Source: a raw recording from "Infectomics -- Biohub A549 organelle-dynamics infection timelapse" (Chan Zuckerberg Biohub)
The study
Live A549 human lung adenocarcinoma cells carrying fluorescent reporters were filmed in 3D on Mantis, a combined label-free and light-sheet microscope, in three wells: uninfected (B2), Dengue virus at MOI 5 (B3) and Zika virus at MOI 5 (B4), 81 fields each.

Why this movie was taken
It is one field of the uninfected control well, with no virus or vehicle added, for comparison with the infected wells. It was not selected for any event and may be uneventful. Left panel: fluorescence, green = CAAX-mScarlet (plasma membrane), magenta = H2B-IFP (nucleus). Right panel: label-free phase of the same field, one plane. There are 11 frames, 120 min apart, from 5 h to 25 h after the other wells were infected (taking the archive's hours post perturbation as the first frame); 0.260 µm per pixel. Fluorescence is a projection that may not span the full cell depth, shown with gamma 0.7 and fixed contrast; the brightest parts can saturate. Bleaching, drift and focus are not corrected. No channel reports infection. Fields of one well can overlap, so they are not independent replicates.

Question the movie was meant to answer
How do the shape, position, number, membrane and nuclei of uninfected A549 cells behave over these 20 h, as a baseline for the infected wells?

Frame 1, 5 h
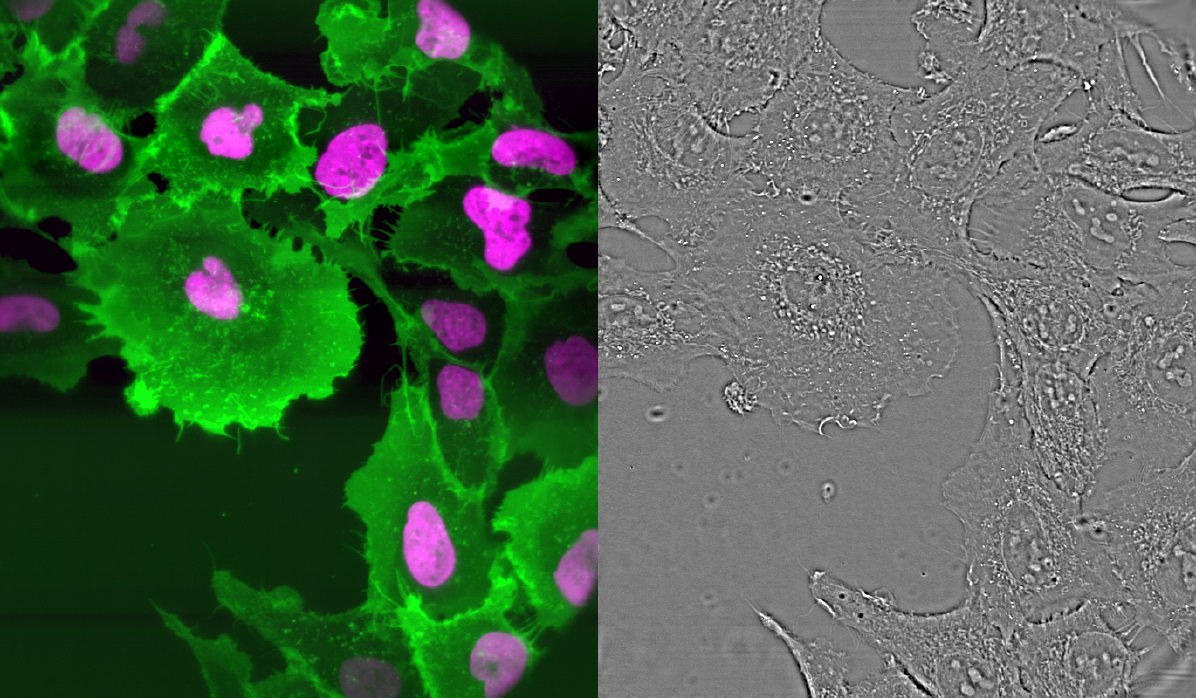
These A549 cells are epithelial cells from a lung adenocarcinoma, growing as an adherent, not quite confluent sheet. CAAX-mScarlet is a lipid-anchored reporter that lines the plasma membrane and also marks some internal vesicles, while H2B-IFP is built into chromatin. Together they show how cells spread, touch, move and divide. Normally, actin polymerisation pushes lamellipodia and filopodia into free space, adhesions and myosin pull the body along, and neighbours restrain one another by contact. This uninfected well sets the baseline against which Dengue or Zika effects on shape, number and nuclei would be judged.

At 5 h the sheet borders a large cell-free gap. One very flat cell has spread into it, with a broad lamella fringed by fine filopodia or retraction fibres; a single frame cannot tell whether that edge is advancing. Granules, probably endosomes, lysosomes or lipid droplets, crowd around its nucleus in phase. Other cells meet through ruffled, spiky borders. All the nuclei look interphase, with nucleoli excluding H2B, and none shows condensed mitotic chromosomes. Several are notched or lobed, including the spread cell's, so irregular nuclei exist here without virus. Two small adjacent nuclei at the gap's flank may belong to recent sisters, though that is a guess.

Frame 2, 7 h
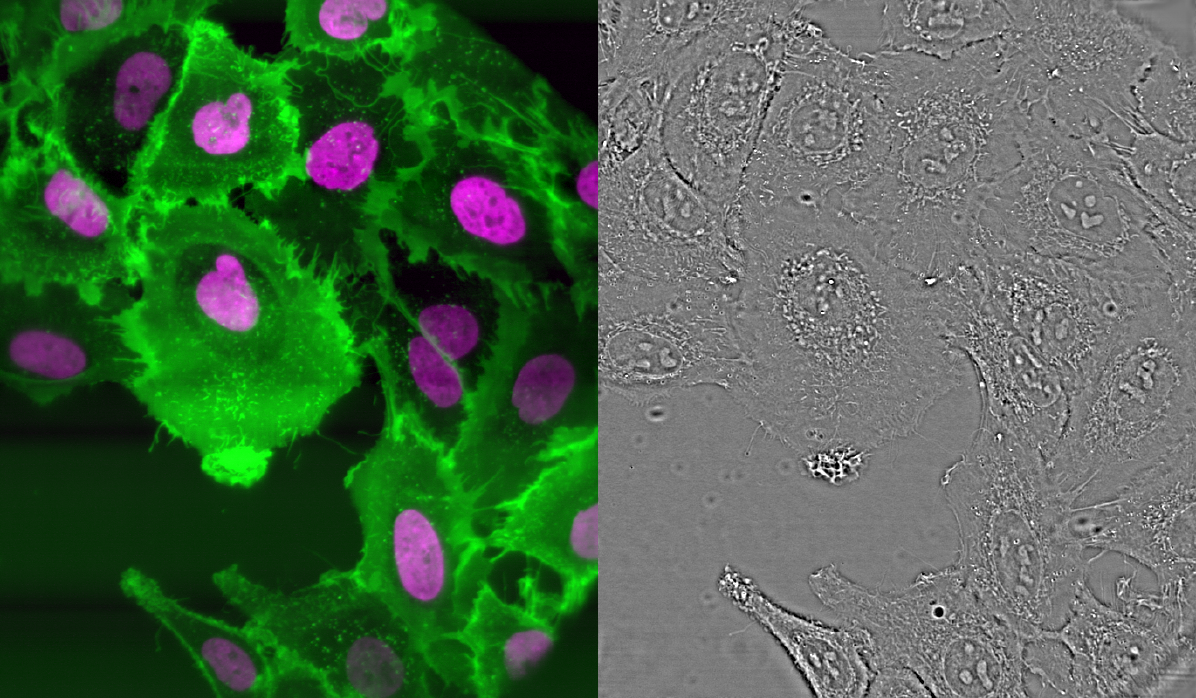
The spread cell is pushing its free edge into the gap: a broad, nearly all-round lamella has become a tapered front. The edge has gained roughly 13 µm in the middle and 4 to 10 µm on either side, so protrusion is strongest in one sector, while only the flanks nearer the cell's rear have drawn in. The tip now carries a bright, folded CAAX-mScarlet cap, dense in phase, most likely ruffled membrane thrown up where a lamellipodium adheres poorly. A smaller tuft sat further along this edge at 5 h, so the ruffle either travelled or re-formed. Spikes along the flanks are probably retraction fibres or filopodia. The nucleus has moved only about 4 µm and keeps its lobe, so the edge is advancing faster than the cell body.

A slender cell across the gap has also pushed forward, bringing its nucleus into view. Upper-left cells have shifted toward the gap, and several small spaces in the sheet have closed, but the large gap remains. A neighbour's multilobed nucleus now looks smoothly oval, if it is the same one, suggesting reversible deformation. No mitosis is visible.

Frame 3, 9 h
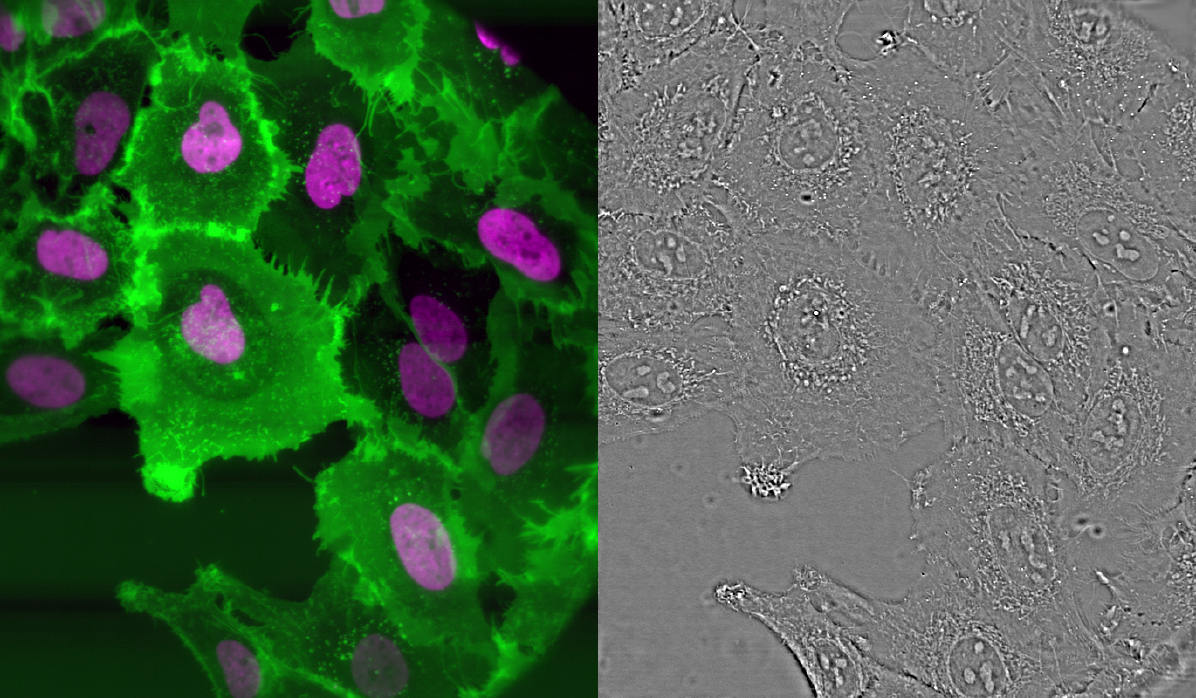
The spread cell is now bracing against neighbours as much as advancing. Its nucleus has moved toward the gap while its free edge has gained little, so the cell body is catching up. The ruffled cap persists but sits at one corner of a blunter front, which suggests a ruffle shifting along the edge rather than a fixed leading tip. At the rear, holes have closed into a straight, bright CAAX-mScarlet border with the next cell, probably apposed or overlapping membranes; one front corner now reaches the cell across the gap.

Cells behind also shift gapward while those opposite barely move, so uniform stage drift cannot explain this. The opposite cells extend and fill in lamellae, narrowing the gap, though a small space has opened near the top of the sheet. One rounded nucleus has become notched, showing again that nuclear shape is changeable without virus. Slivers of bright H2B-IFP at the imaged margin are cut off and cannot be staged; elsewhere no mitosis is visible.

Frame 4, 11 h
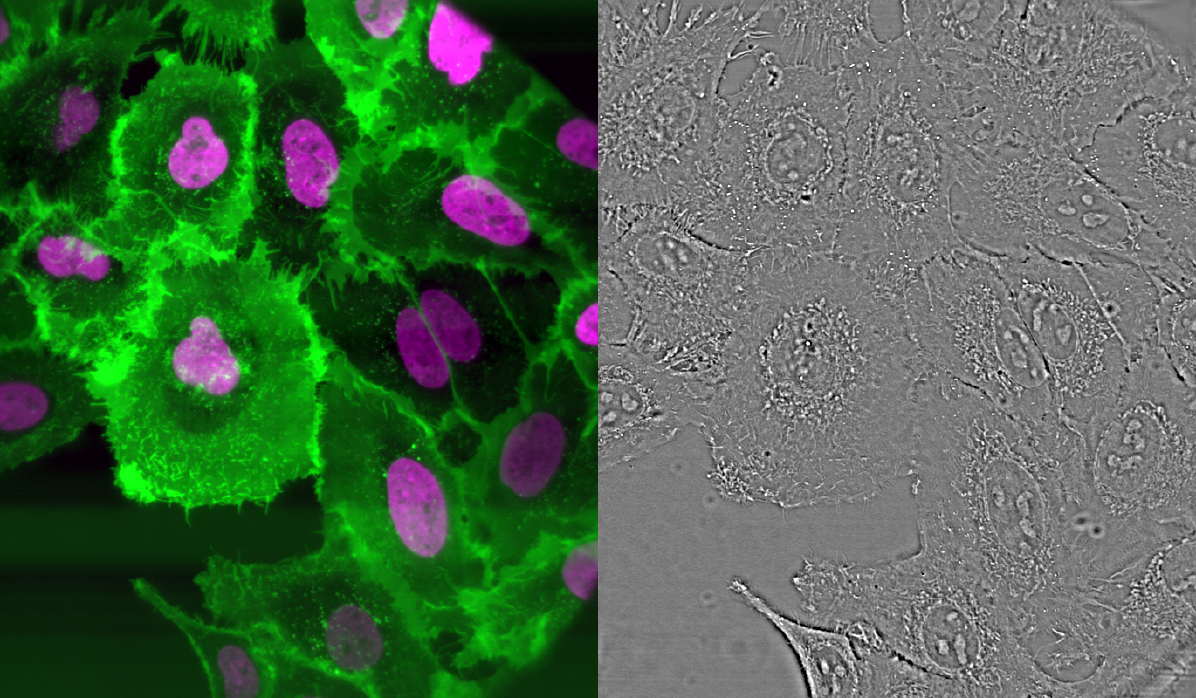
The spread cell is now advancing along a broad front. The front that was pulled to one corner at 9 h has filled in across its width, and the nucleus has moved about 8 µm gapward. The ruffled cap has shrunk to a small corner patch, so it was probably surplus membrane that the advancing lamella has since flattened or reabsorbed. Short CAAX-mScarlet ridges, perhaps microvilli or small dorsal folds, have multiplied behind the edge.

At its rear, the straight bright border seen at 9 h has broken into spiky, interleaved edges, so that contact was not a stable junction. A new straight border now runs along its flank, where the cell opposite has pushed in a lamella and carried its own nucleus forward, narrowing the gap from that side.

The possible sister nuclei have rotated side by side with a membrane line still between them, which favours two cells over one binucleate cell. No mitotic figure is evident; one very bright, irregular nucleus at the margin is too saturated to stage.

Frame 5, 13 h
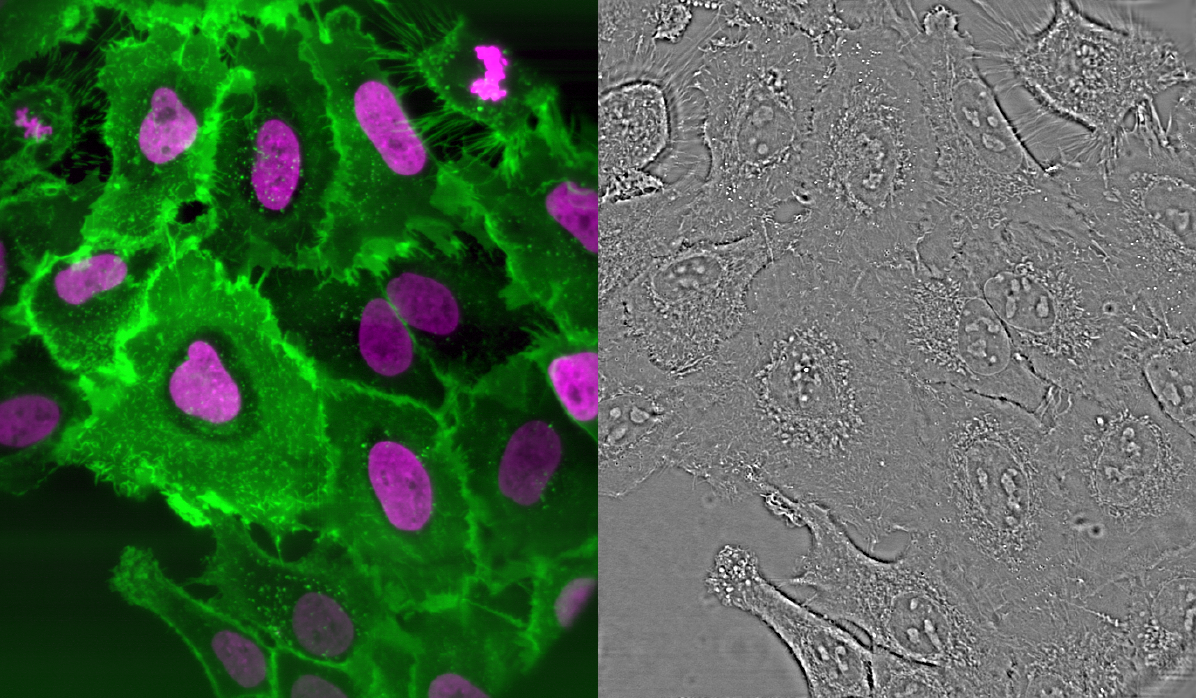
Two cells at the edge of the field away from the gap are in mitosis, the first clear divisions here. H2B-IFP has condensed into a ragged bar in one, probably late prometaphase or metaphase seen edge-on, and into a smaller clump in the other. Both bodies have drawn in, one nearly round and the other still angular, leaving CAAX-mScarlet retraction fibres. Rounding is normally driven by cortical myosin and osmotic swelling, while the fibres keep hold of the substrate (PMC7423972). The very bright, irregular nucleus at 11 h probably belonged to the bar-bearing cell before or during early condensation. So baseline cells also retract and open local spaces when dividing.

The spread cell has reached the cell opposite, which moved forward too, and membrane strands span the small holes between them. Its ruffle now lies at that meeting point. Its nucleus looks more teardrop-shaped because the neck of its lobe is broader, but the knob itself persists, so this deformation is a lasting one. The suspected sisters stay paired, still separated by membrane.

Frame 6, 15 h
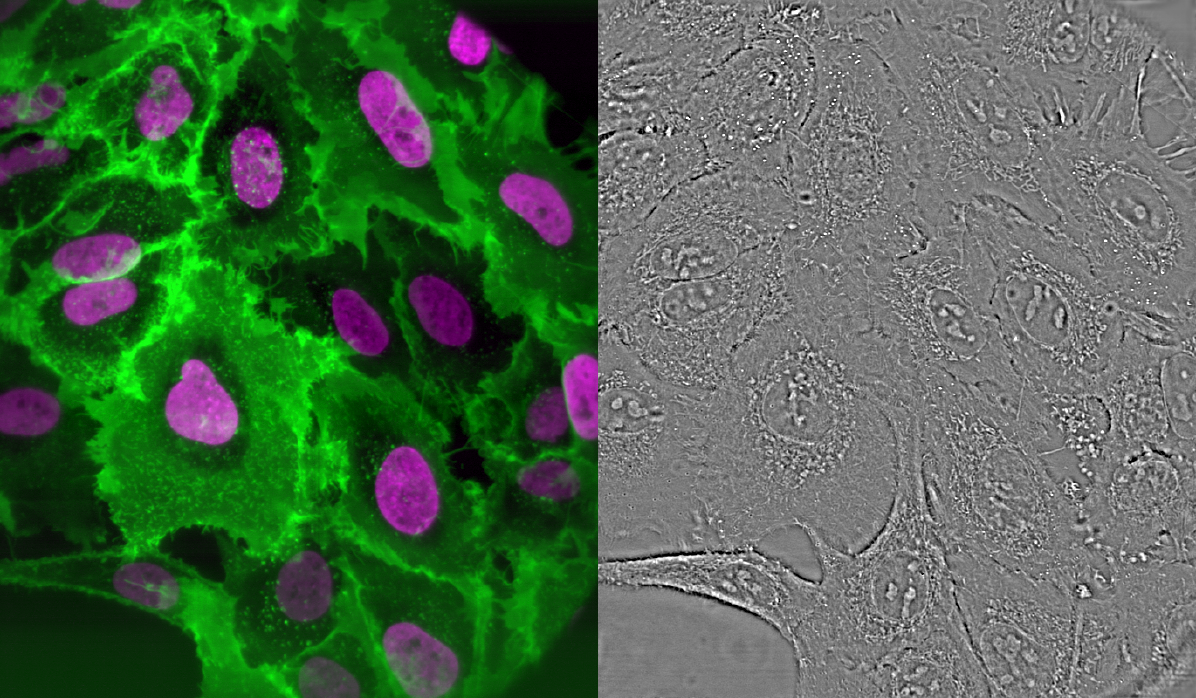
The sheet is resealing after division. Both mitotic figures are gone: one site now holds a compact, bright H2B-IFP nucleus, probably a daughter with chromatin still dense, and the other has elongated nuclei that may be daughters, though the margin cuts them. A flat neighbour has moved into the space opened by rounding. Near the opposite side, a dim nucleus has been replaced by two smaller ones of similar brightness beside fresh holes, so that cell probably divided between frames.

The suspected sisters have moved apart, with a wider stretch of cytoplasm and border between their nuclei. Elsewhere two nuclei, each with nucleoli, now abut across bright CAAX-mScarlet; a neighbour crawling in is likelier than a division.

The slender cell now stretches along the gap as a strand with concave edges, suggesting contractile tension between anchored ends. The spread cell is slowing: its nucleus has crept about 5.5 µm further the same way, against 7 to 9 µm in each of the three intervals before, as expected once neighbours restrain it. The nuclear knob is still present.

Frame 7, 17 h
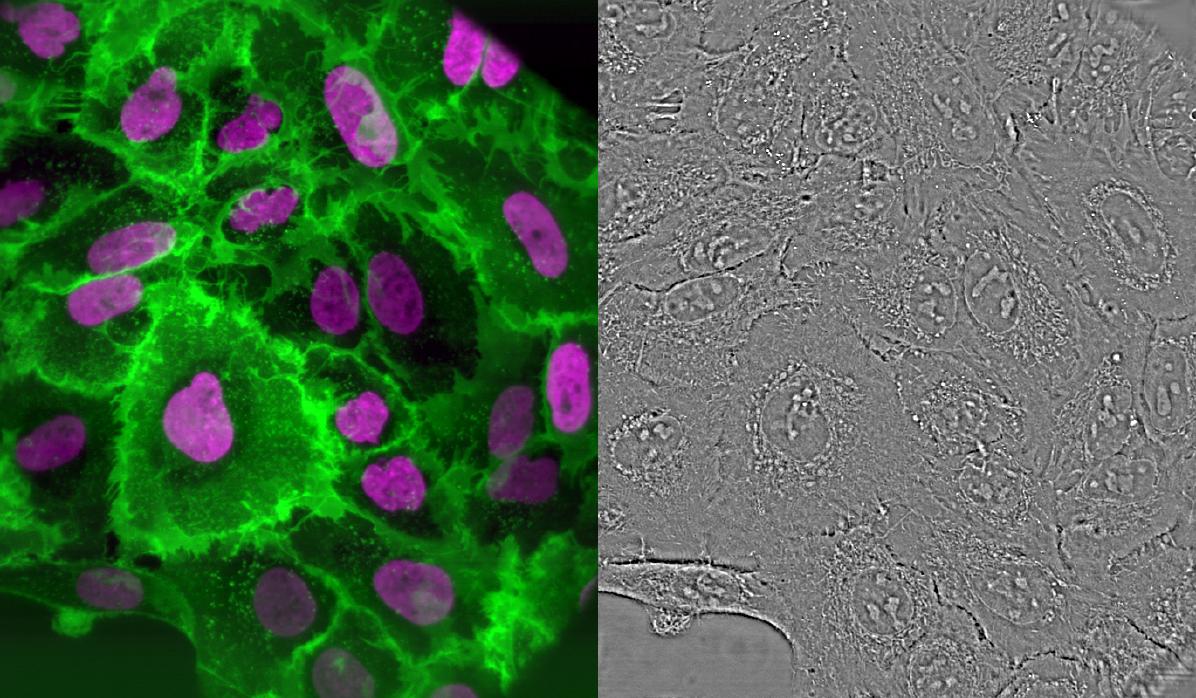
Two more cells have completed division within this interval, and their daughters have already flattened back into the sheet. Above the spread cell, one oval nucleus has become two small, creased, lobed ones; its speckled H2B-IFP and faint nucleoli at 15 h may have been late G2 or prophase. On the spread cell's other flank, a second nucleus has become two compact, bright ones. CAAX-mScarlet borders run between the daughters, so cytokinesis is well advanced. Their irregular outlines probably reflect nuclear envelopes re-forming and chromatin still decondensing, another way baseline nuclei become lobed.

The pair I inferred had divided by 15 h now has larger nuclei and its holes have closed, supporting that reading. The suspected sisters have come closer again, so their separation was not lasting.

The spread cell has sealed most of the hole at its front and keeps a fringed, rounded outline, its nucleus barely shifted. The slender cell has put out a stubby, phase-dense bleb or ruffle into the gap.

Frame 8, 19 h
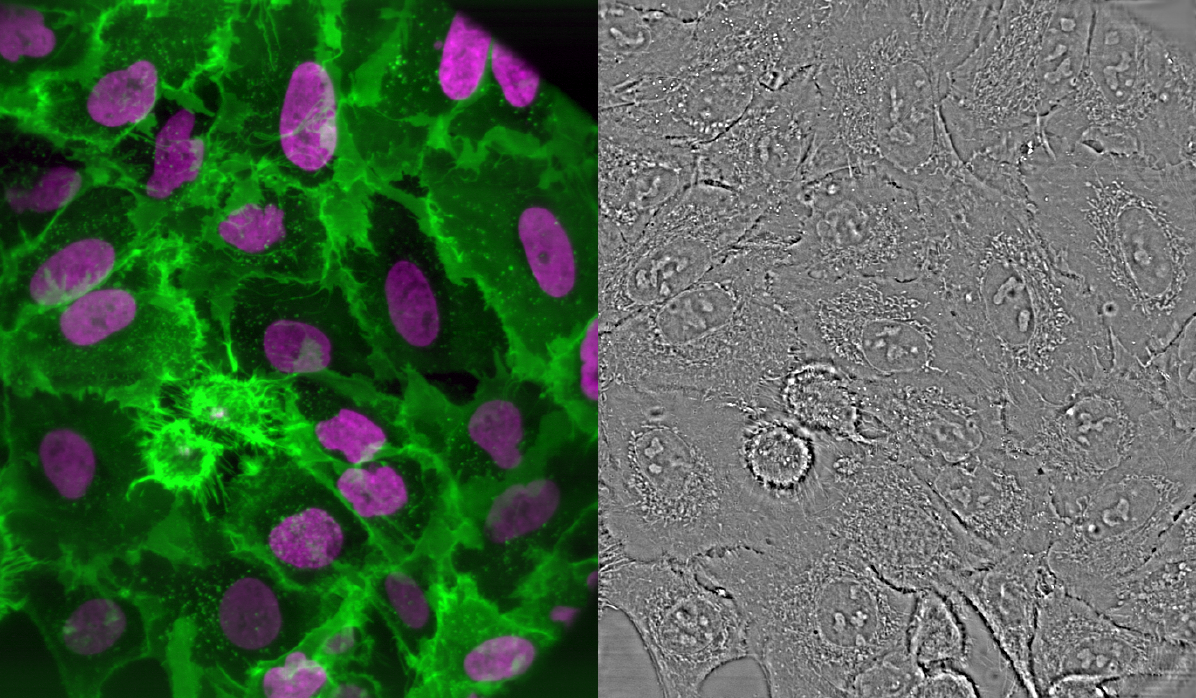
The spread cell has most likely rounded up and divided. Its flat lamella and large knobbed nucleus are gone, and near the same site two similar, thick, phase-dense bodies lie side by side. Dense retraction fibres radiate from them, the adhesive traces of that once broad footprint. Anaphase or cytokinesis within two hours fits, since the nucleus still looked interphase at 17 h. H2B-IFP shows only a small, weak spot in each body, perhaps because the chromatin sits above the imaged depth, so the stage is uncertain; apoptotic shrinkage is possible but explains the pairing less well.

Neighbours have taken over the vacated ground, the left-hand one with a broad lamella. One of the suspected sisters has travelled toward the new pair and left its partner, so their nuclei now sit about 32 µm apart, which confirms that they are separate cells; the two abutting nuclei are still side by side. The daughters above, already apparent at 17 h, remain lobed, so irregularity outlasts division by at least two hours. Below the new pair, a round nucleus now shows coarsely speckled H2B-IFP and no clear nucleoli in phase, as expected in prophase.

The slender cell has spread, shrinking the gap, while new slits have opened along the sheet's lower border around thick, phase-dense cells.

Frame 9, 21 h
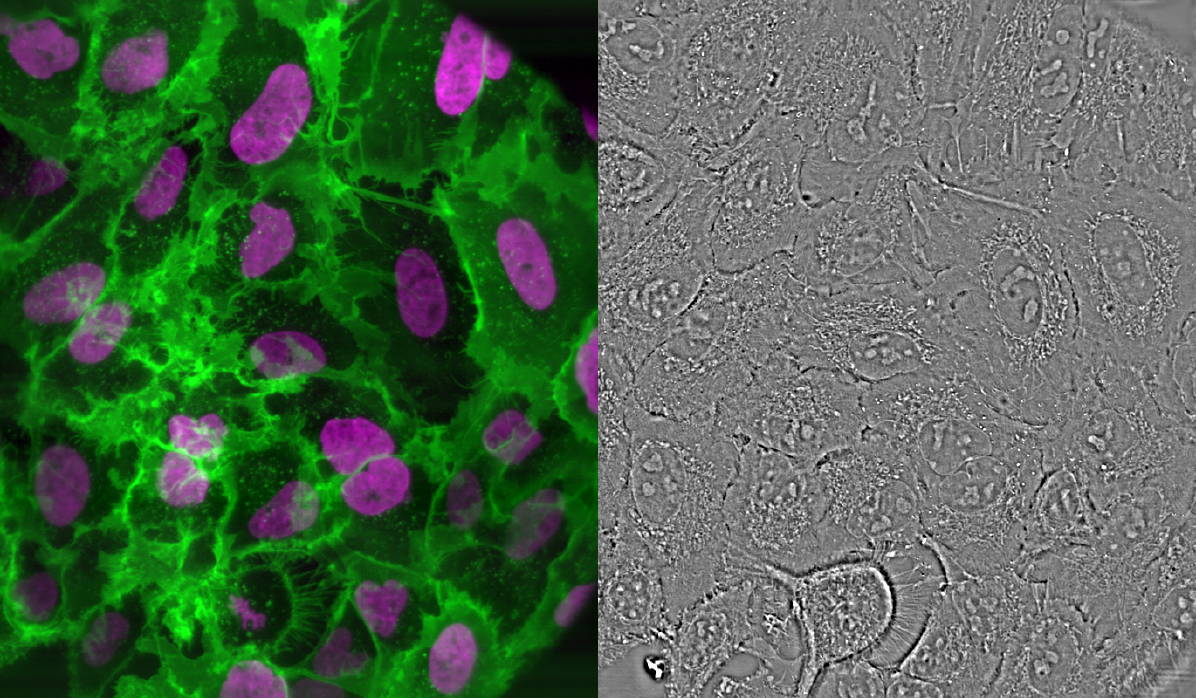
The division I inferred at 19 h has completed. Where the two thick bodies stood, two lobed, creased nuclei with strong H2B-IFP signal, each about 40% of the spread cell's total at 17 h, now lie against each other with a CAAX-mScarlet border between them. Apoptosis is therefore very unlikely, and the weak chromatin spots were probably nuclei above the imaged depth. Within two hours the daughters have flattened, and ruffled membrane has replaced the radiating fibres.

A cell at the sheet's lower border has entered mitosis: its H2B-IFP forms a ragged bar, probably late prometaphase or metaphase. Its body has drawn in to a phase-dense, angular outline, leaving a fan of retraction fibres on one flank. By position it came from a smooth, dim nucleus. The speckled nucleus beside that one has most likely divided as well: it is gone, and two creased nuclei about 34 µm apart, each with roughly half its total H2B-IFP, now flank the mitotic cell. Its speckling was therefore probably prophase condensation.

The older lobed daughters are smoothing, one now elongated and one kidney-shaped, so post-mitotic irregularity seems partly transient. The lower gap has largely filled.

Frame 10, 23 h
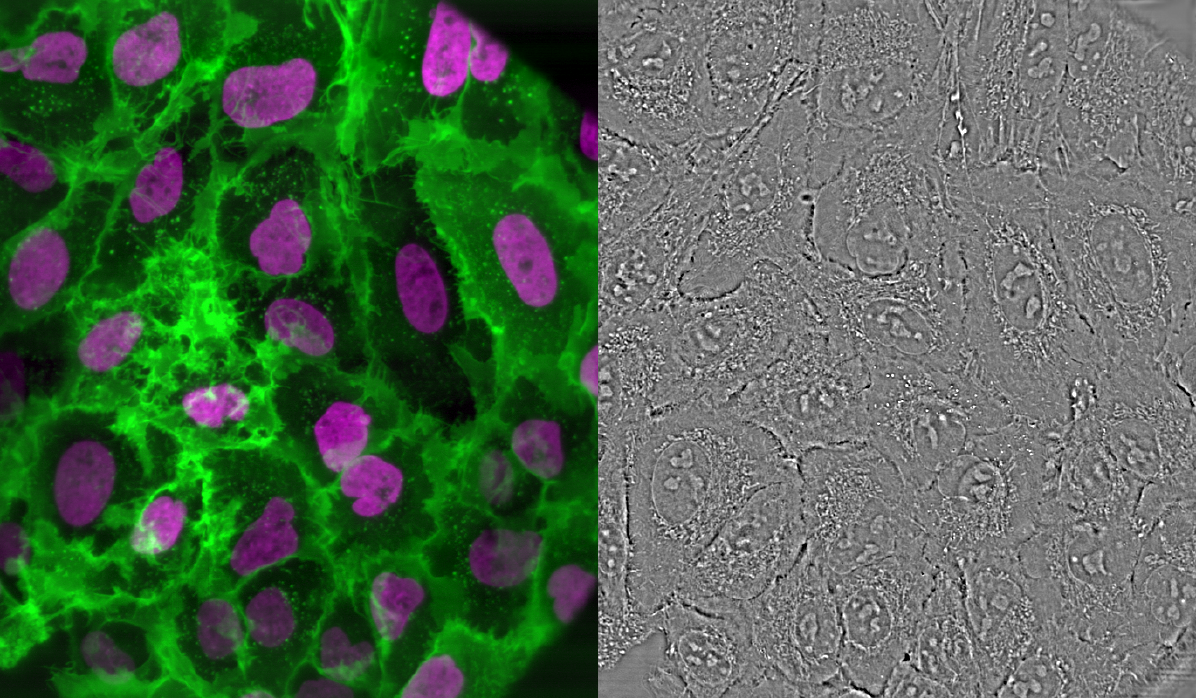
The mitotic cell at the sheet's lower border has most likely divided. Its chromosome plate is gone, and two smooth, dim H2B-IFP nuclei with nucleoli lie side by side at the site with CAAX-mScarlet between them. Their dimness matches the mother nucleus, supporting the lineage, and the fan of retraction fibres has been lost as the daughters respread. Unlike earlier daughters, both nuclei are already smooth, so lobing is a common but not obligatory result of division.

The lobed, creased daughters, probably the spread cell's, have parted: their nuclei now sit roughly 35 µm apart instead of about 12 µm, with folded membrane between them. Sisters here can separate by migrating within hours of division. The upper nucleus is still creased, while the lower is more oval. A second adjacent pair further left has also drawn apart, from about 13 to 27 µm, but the pair to the right remains touching and one of its nuclei is now deeply notched. The kidney-shaped nucleus also stays indented, so smoothing is uneven.

